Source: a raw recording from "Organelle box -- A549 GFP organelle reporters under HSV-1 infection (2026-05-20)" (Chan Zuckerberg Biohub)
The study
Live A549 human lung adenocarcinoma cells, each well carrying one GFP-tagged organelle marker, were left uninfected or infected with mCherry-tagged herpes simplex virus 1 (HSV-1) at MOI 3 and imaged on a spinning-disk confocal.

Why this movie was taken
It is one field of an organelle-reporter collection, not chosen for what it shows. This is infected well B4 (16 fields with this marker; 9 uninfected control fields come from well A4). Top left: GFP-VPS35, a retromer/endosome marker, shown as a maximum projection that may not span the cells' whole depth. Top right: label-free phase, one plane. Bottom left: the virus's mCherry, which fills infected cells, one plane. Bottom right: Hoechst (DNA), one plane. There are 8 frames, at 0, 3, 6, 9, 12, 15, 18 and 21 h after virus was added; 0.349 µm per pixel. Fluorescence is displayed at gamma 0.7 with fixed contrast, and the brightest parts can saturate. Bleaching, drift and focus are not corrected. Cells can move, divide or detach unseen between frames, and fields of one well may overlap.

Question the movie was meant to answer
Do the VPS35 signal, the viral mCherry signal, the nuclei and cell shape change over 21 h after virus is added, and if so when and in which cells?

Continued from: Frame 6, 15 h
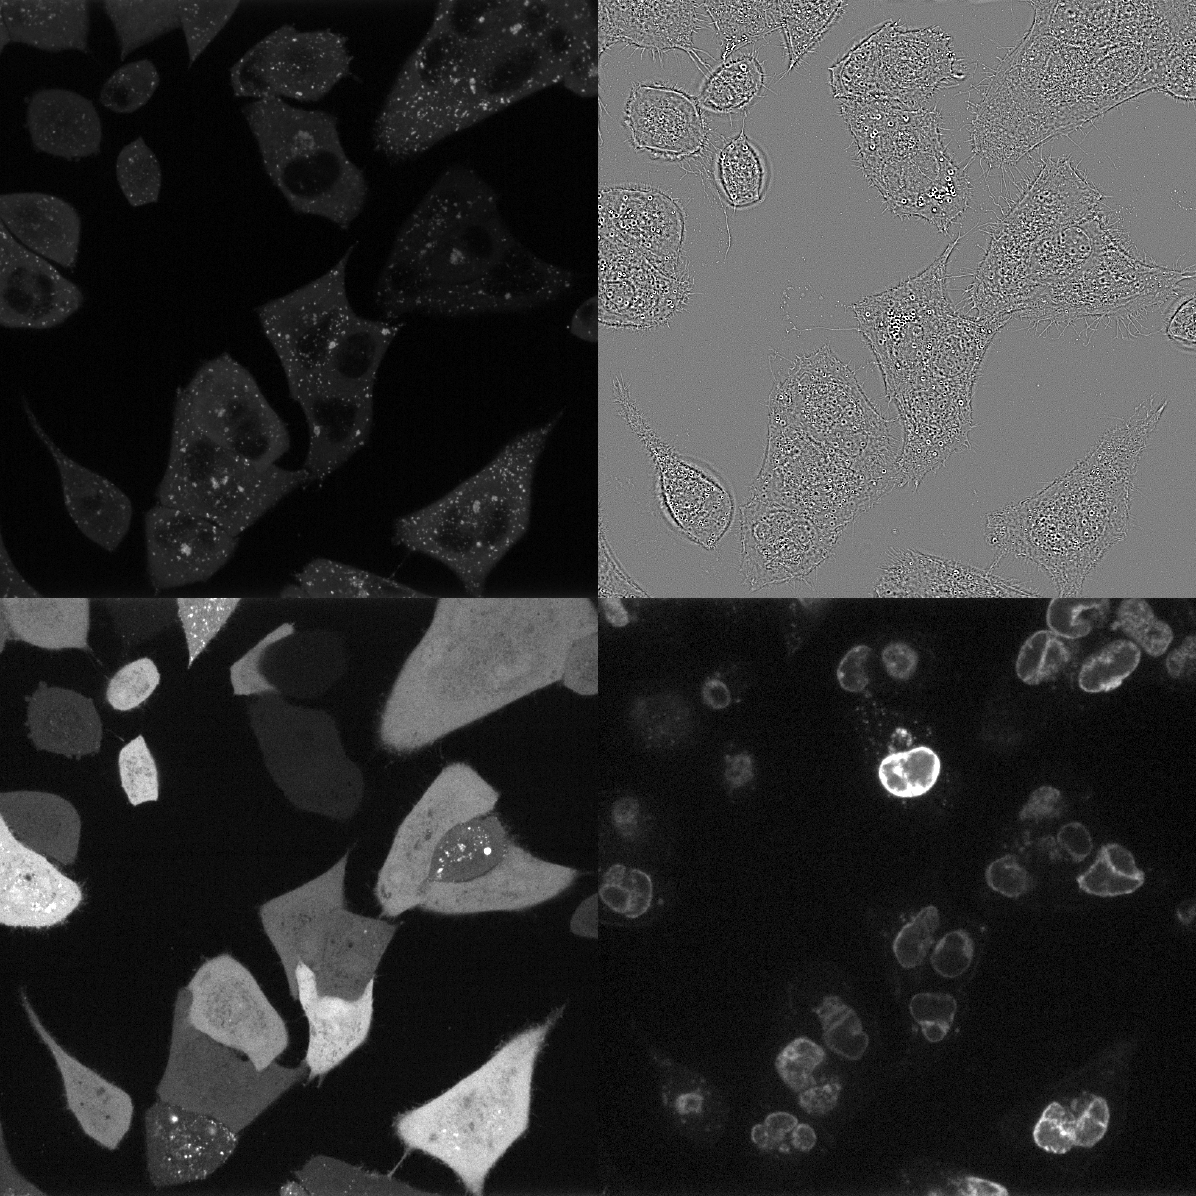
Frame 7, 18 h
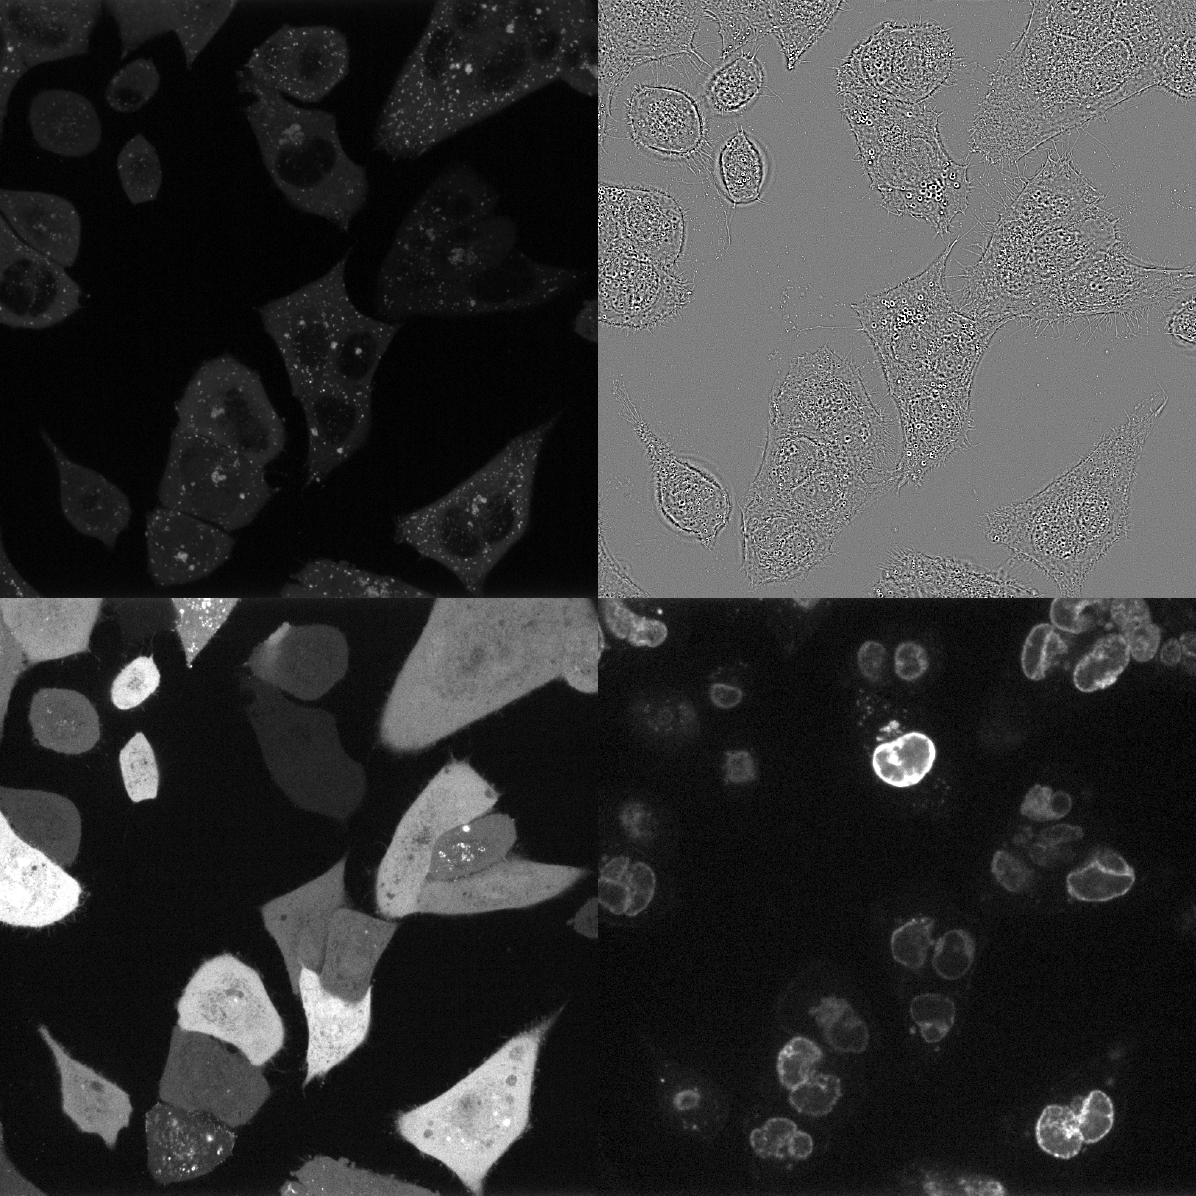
Viral protein is building up in the last low cells: the wedge's nearly negative neighbour in the upper-middle group has brightened across its whole body. The wedge itself is less distinct, kept as a bright strip at the outer margin from which signal fades inward. HSV-1 glycoproteins can fuse infected cells, and leakage between these two would resemble this. However, freely mixing cytosolic protein should equilibrate within minutes, and two nuclei have lain side by side here since 0 h, so they are no sign of fusion. The wedge more simply overlaps a neighbour that is making its own mCherry.

The lower cluster's upper cell has brightened further against a sharp border, while its neighbours have partly drawn apart.

Below the overlapping pair, the weakly positive cell's nuclear septum has broken into inward clumps, perhaps as replication compartments coalesce. The lower-right cell contains round mCherry-excluding spaces, probably vacuoles; its mCherry puncta have enlarged, and VPS35 clumps between its two nuclei. Puncta are fainter or sparser in the right-centre group. Across this field they stand out at about three-quarters of their starting density, whereas three uninfected fields kept over 90%, so bleaching alone is an unlikely cause. Retromer persists on membranes, so its loss is not established.

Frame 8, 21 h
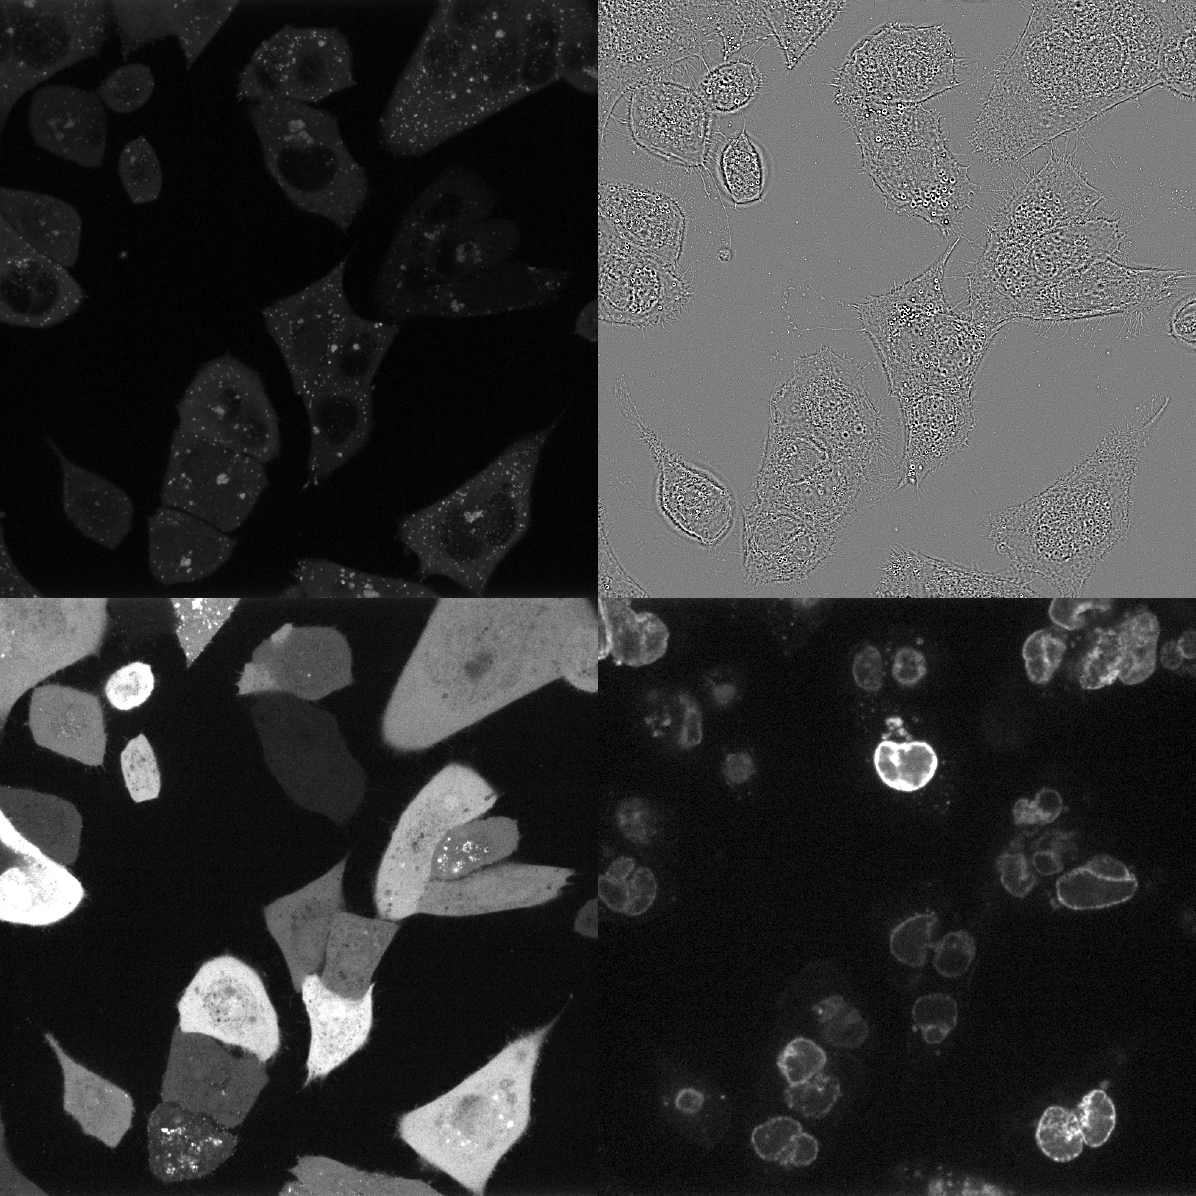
Viral mCherry keeps rising in the upper-middle pair without blending: the wedge is distinct again as bright patches at two edges of its moderately positive neighbour. Freely mixing cytosol would not stay this uneven over three hours, so overlapping cells making their own mCherry still fit better than fusion.

The compact upper-left cell has re-spread into a polygon as its mCherry rises and VPS35 clumps gather centrally. mCherry puncta have coarsened in the bottom cluster cell and formed ring-like groups in the right-centre cell. Only in the right-centre cell do they crowd around a VPS35 clump, perhaps where virus is being enveloped or endosomes are collecting viral protein. In the bottom cluster and lower-right cells the brightest mCherry puncta lie apart from the VPS35 clump, which argues against one shared compartment, though the differing optical depths limit any colocalization claim.

In the low-mCherry upper-middle cell, mCherry has stopped rising, yet the nuclear interior has cleared further to a bright, indented rim, as expected if replication compartments merge. Retromer stays punctate in most cells, but mean VPS35 signal within cells is down about 43% since 0 h, against 15–26% in uninfected fields. The followed cells remain attached, without widespread lysis by 21 h.

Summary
Retromer, reported by GFP-VPS35, sorts cargo on endosomes while HSV-1 expresses its genes in the nucleus and later takes its envelope from recycling endocytic membranes [PMC8262985]. At 0 h, spread A549 cells carried many VPS35 puncta and no viral mCherry. By 3–6 h most had contracted, leaving retraction fibres, some without detectable mCherry; one cell with condensed DNA at 3 h re-formed its nucleus and later became strongly mCherry-positive. Viral mCherry appeared in a subset of cells by 6 h, then rose at each cell's own pace, reaching nearly all by 21 h, still very unequally. Hoechst-stained chromatin moved to the nuclear rim, first in some positive cells at 6 h and in many by 9 h, probably because unlabelled replication compartments pushed it outward. Several cells re-spread from 9–12 h. VPS35 stayed punctate but dimmed and thinned, and coarse clumps formed near nuclei in several cells by 15–21 h. The fusions considered at 12 and 18 h were not supported, and most followed cells remained attached.

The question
Largely answered. Viral mCherry is absent at 3 h, present in some cells at 6 h, widespread by 12–15 h and brightest at 21 h; uninfected fields stay at background. Nuclei change from filled to rim-like in some positive cells at 6 h and many from 9 h, and uninfected nuclei stay mostly filled. Cell shape changes earliest: the area covered by cells falls 38% by 6 h (38–51% in three infected fields) while three uninfected fields gain 10–20%. Some cells re-spread later, but total area does not recover. Contraction starts before mCherry. Mean VPS35 signal within cells falls 43% by 21 h (43–62% in the infected fields, 15–26% in uninfected ones), and puncta density drops from about 81 to 57 per 1000 µm², with only slight loss in uninfected fields. Bleaching alone is thus unlikely to explain the VPS35 change. Infection is the likely cause of all four changes, but the comparison is one well against one well, and focus, altered cell thickness or lower GFP-VPS35 production could also contribute to the dimming.

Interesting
1. Nuclear remodelling is uncoupled from mCherry level. The upper-middle cell with the brightest Hoechst nucleus stayed dim in mCherry, level from 15 to 21 h, yet its nucleus emptied to a rim. Viral DNA replication may proceed despite low reporter accumulation. I am confident of the mismatch, not its cause; ICP8 or EdU labelling with tracked mCherry would test it.

2. VPS35 clumps gather beside nuclei, even in that low-mCherry cell, where cytoplasmic Hoechst specks collect at the same spot in the same shape from 15 h. Endosomes may cluster toward the microtubule-organizing centre, carrying or trapping Hoechst-stained material. Confidence is high for the match in this cell, moderate for a viral cause; label EEA1, LAMP1, the Golgi and microtubules in full z-stacks.

3. Bright mCherry puncta dominate a few cells with modest diffuse signal, such as the bottom cluster and right-centre cells, from 9–12 h. They crowd around a VPS35 clump in the right-centre cell but lie apart from it in the bottom cell. They could be viral assemblies or viral protein taken up by endosomes. The pattern is clear, its identity unknown; correlative electron microscopy, or comparing uptake inhibitors with viral DNA-polymerase inhibition, could separate these.

